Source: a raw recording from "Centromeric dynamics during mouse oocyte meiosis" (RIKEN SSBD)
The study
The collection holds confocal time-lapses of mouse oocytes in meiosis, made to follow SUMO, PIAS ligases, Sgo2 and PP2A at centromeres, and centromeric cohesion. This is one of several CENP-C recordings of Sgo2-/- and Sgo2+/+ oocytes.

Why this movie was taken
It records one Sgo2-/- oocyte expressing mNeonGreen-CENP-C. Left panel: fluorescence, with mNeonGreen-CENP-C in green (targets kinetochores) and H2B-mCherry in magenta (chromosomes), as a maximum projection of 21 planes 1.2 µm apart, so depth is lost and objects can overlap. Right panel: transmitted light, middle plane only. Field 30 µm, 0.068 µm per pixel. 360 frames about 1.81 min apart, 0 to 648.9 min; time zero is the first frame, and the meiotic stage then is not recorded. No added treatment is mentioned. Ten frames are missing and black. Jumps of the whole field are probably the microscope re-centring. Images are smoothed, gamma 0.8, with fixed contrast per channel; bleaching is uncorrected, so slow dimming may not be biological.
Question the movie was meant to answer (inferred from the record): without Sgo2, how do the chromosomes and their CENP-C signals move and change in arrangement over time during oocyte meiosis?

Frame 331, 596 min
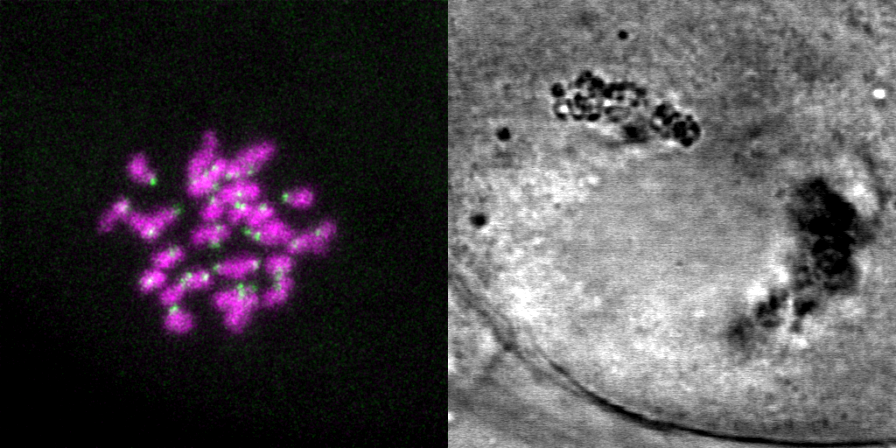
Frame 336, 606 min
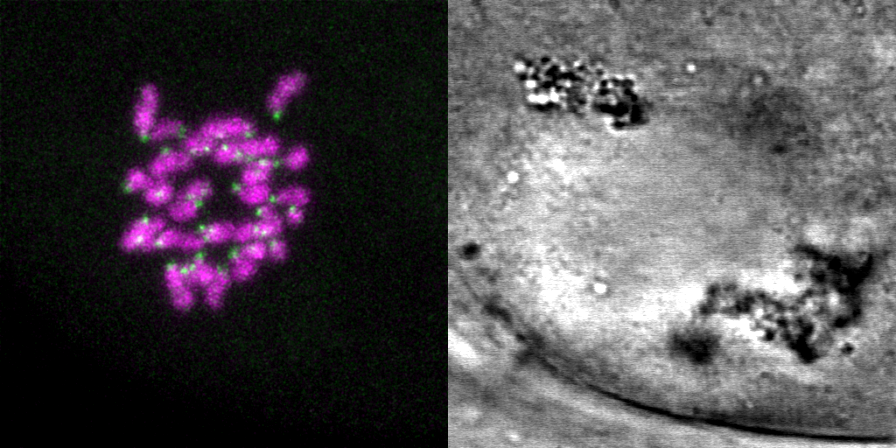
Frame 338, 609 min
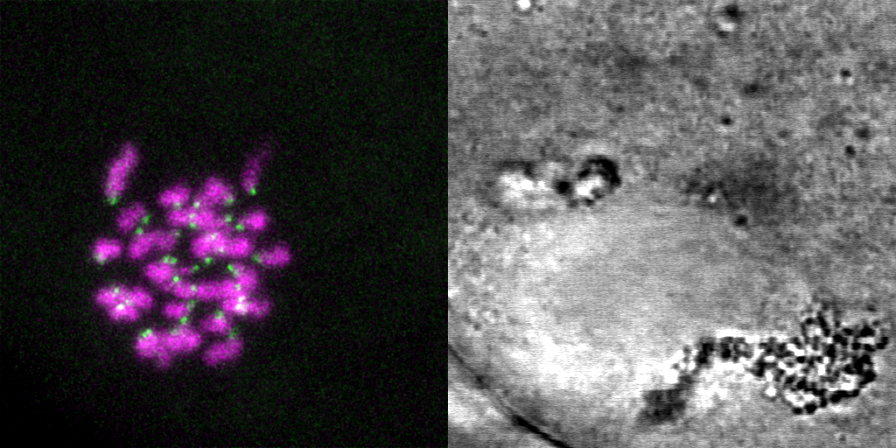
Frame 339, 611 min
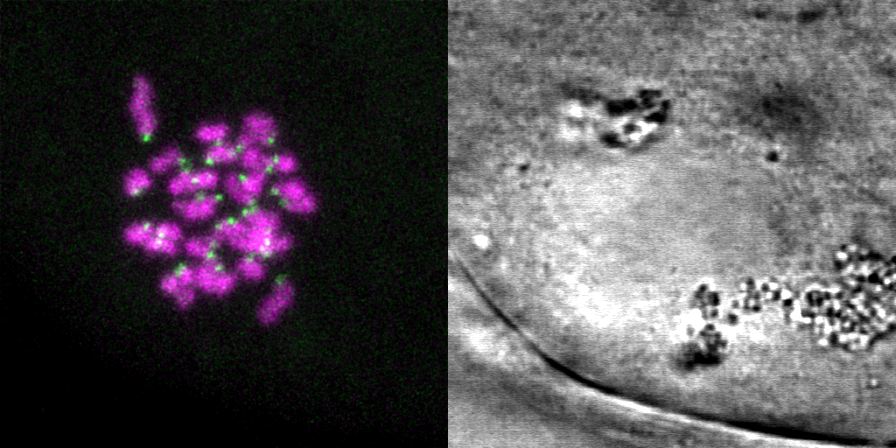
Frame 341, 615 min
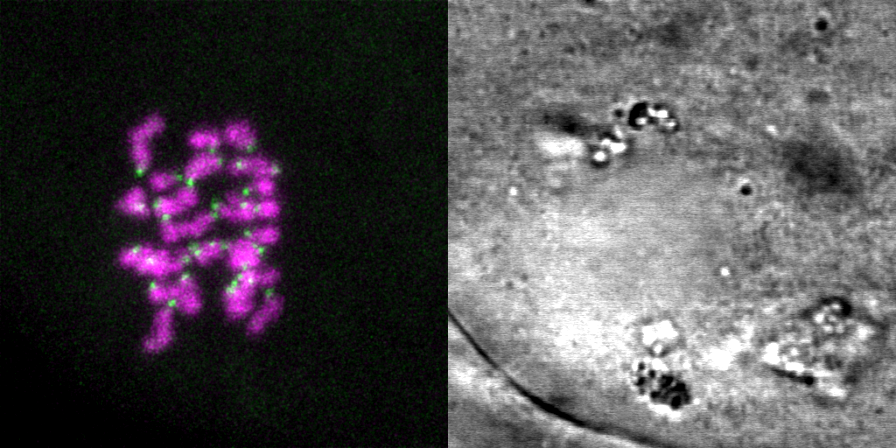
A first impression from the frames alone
Scattered chromatids point kinetochores inward and arms outward. Seen: from 596 min, and clearly at 606-649 min, most isolated rods with a resolved focus carry CENP-C on the end facing the group, even when several micrometres away. Free diffusion would give random orientation. Known: unpaired chromatids can attach to microtubules from one side, and chromokinesins push arms away from poles. Inference: the group may surround a common pole or bundle, like a monopolar or collapsed spindle, with arms ejected outward. Attachment to one central structure differs from failed alignment on a bipolar spindle.

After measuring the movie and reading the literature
Scattered chromatids keep their kinetochores facing inward
In one mouse egg lacking Sgo2, chromosome rods scattered after the first division kept their attachment ends toward the middle of the group and their arms outward in 150 of 162 two-dimensional measurements; what holds them that way was not imaged.

The tests that would show the cause could not be run: there is no tubulin signal, no depth, no inhibitor, and no other movie at this stage. What follows is one oocyte seen in projection.

The orientation is real in that oocyte. After the first polar body forms, its chromosomes resolve into short rods, many with one CENP-C focus at an end. Among clear rods more than 4 um from the centre, 150 of 162 rod-frames point the kinetochore inward, mean cosine 0.67 against at most 0.21 after shuffling; beyond 7 um, 58 of 60. These are repeated views of at most ten rods at a time; by track fragment it is 46 of 52. In anaphase I of the same movie, where kinetochores lead toward the poles, the measurement reverses, with 3 of 29 inward, so projection or method does not force the answer. Near the centre there is no consistent direction (5 of 12), and orientation weakens with time, 0.76 to 0.63.

The group widens from 4.6 to about 6.3 um. Sustained outward travel is shown for one rod, 6.3 to 10.7 um, its arm leading; of 19 fragments, 7 end farther out and 12 nearer. General ejection is not shown.

The likeliest cause, inferred, is attachment from one side to a spindle lying inside the group, with arms pushed outward, as Kid is known to do (PMC4742958). The group lies over or around a smooth, organelle-poor zone, but rods do not point at its smoothest spot better than at the centroid. A common pole or collapsed spindle is unsupported: the fitted convergence point jumps 2.6-9.7 um from the centroid, and a bipolar spindle seen end-on would look alike. That rods are single chromatids is also inferred, as foci counts do not settle it.

None of five other movies reaches this stage, so dependence on Sgo2 is untested. The source paper was not found; the record is silent.

The nearest paper opened, PMC6680117, tracks normal prometaphase II and finds large poleward excursions without a ring. Single chromatids after Sgol2 loss (PMC3816256) and microtubule-driven scattering of unpaired chromatids (PMC9858517) are known. What is left as new is the measured inward orientation in one mutant oocyte, an expected behaviour for rods attached from one side.

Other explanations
Rough shares of the geometry, which sum to 100%.
1. Bipolar or barrel spindle seen obliquely or end-on, chromatids around it like a belt or rosette: 50%. For: ring at frames 336-344; belt known in mouse MI (PMC3816256). Against: normal prometaphase II has no belt (PMC6680117), and no plate follows.
2. Monopolar or collapsed spindle, arms ejected: 15%. For: radial pattern. Against: no stable convergence; 12/19 fragments do not end farther out.
3. Several poles: 15%. For: falling cosine and unstable fits. Against: outer rods still face roughly one interior.
4. Ordinary prometaphase II excursions of paired sisters: 10%. For: right stage (about 2.3-3.4 h after anaphase I) and range, up to 15 um (PMC6680117). Against: those run in parallel toward poles, and poleward travel should put kinetochores outward, as in anaphase I here. No wild-type recording at this stage to compare.
5. Damage after about 10 h of imaging, or a non-microtubule tether: 10%. Damage might explain the spread, less easily the orientation; not tested.
Random orientation or a segmentation artefact: under 3%, from the shuffle and opposite sign in anaphase I. Non-independence of rod-frames remains.

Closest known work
Papers opened were read as passages, not whole.
Nearest: PMC6680117 (opened): 3D CENP-C/H2B tracking of normal mouse prometaphase II; excursions of 6-7 and up to 15 um, syntelic attachments near poles, no equatorial ring. Same stage and markers; differs in paired sisters and poleward motion.
PMC3816256 (opened): same gene lost; single chromatids in metaphase II spreads; in MI, chromosomes sit loosely on the spindle ball and stretch rather than form a belt. No live MII orientation in passages read.
PMC9858517 (opened): unpaired chromatids scatter in MII eggs through microtubule dynamics, limited by actin; measures scatter volume, not kinetochore direction in passages read.
PMC12618256 (opened): REC8 degron, same scatter measure.
PMC8629431 (opened): single chromatids after centromeric REC8 cleavage, partly with live CENP-C; orientation not treated in passages read.
PMC5612927 (opened): single sisters in MII after Mps1 inhibition; orientation not treated.
PMC4742958 (opened): Kid, polar ejection and arm orientation in HeLa; a candidate mechanism, different system.
Left as new: only the measured kinetochore-in orientation of scattered rods in one Sgo2-/- meiosis II oocyte.

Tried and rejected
First segmentation accepted weak noise peaks inside round, end-on chromatids and gave mixed directions, some strongly outward; replaced by a brightness cut-off and an end-of-rod criterion. That criterion removes ambiguous rods, so the counts apply to clear rods only. A one-pole convergence fit was unstable. Using the smoothest transmitted-light spot as centre lowered the mean cosine in all three windows, and it sometimes fell on unrelated areas. Foci counts of 23-61, by threshold and frame, cannot prove 40 chromatids. Outward travel of individual rods: 7/19 fragments farther out, 12/19 nearer, so general ejection was dropped.

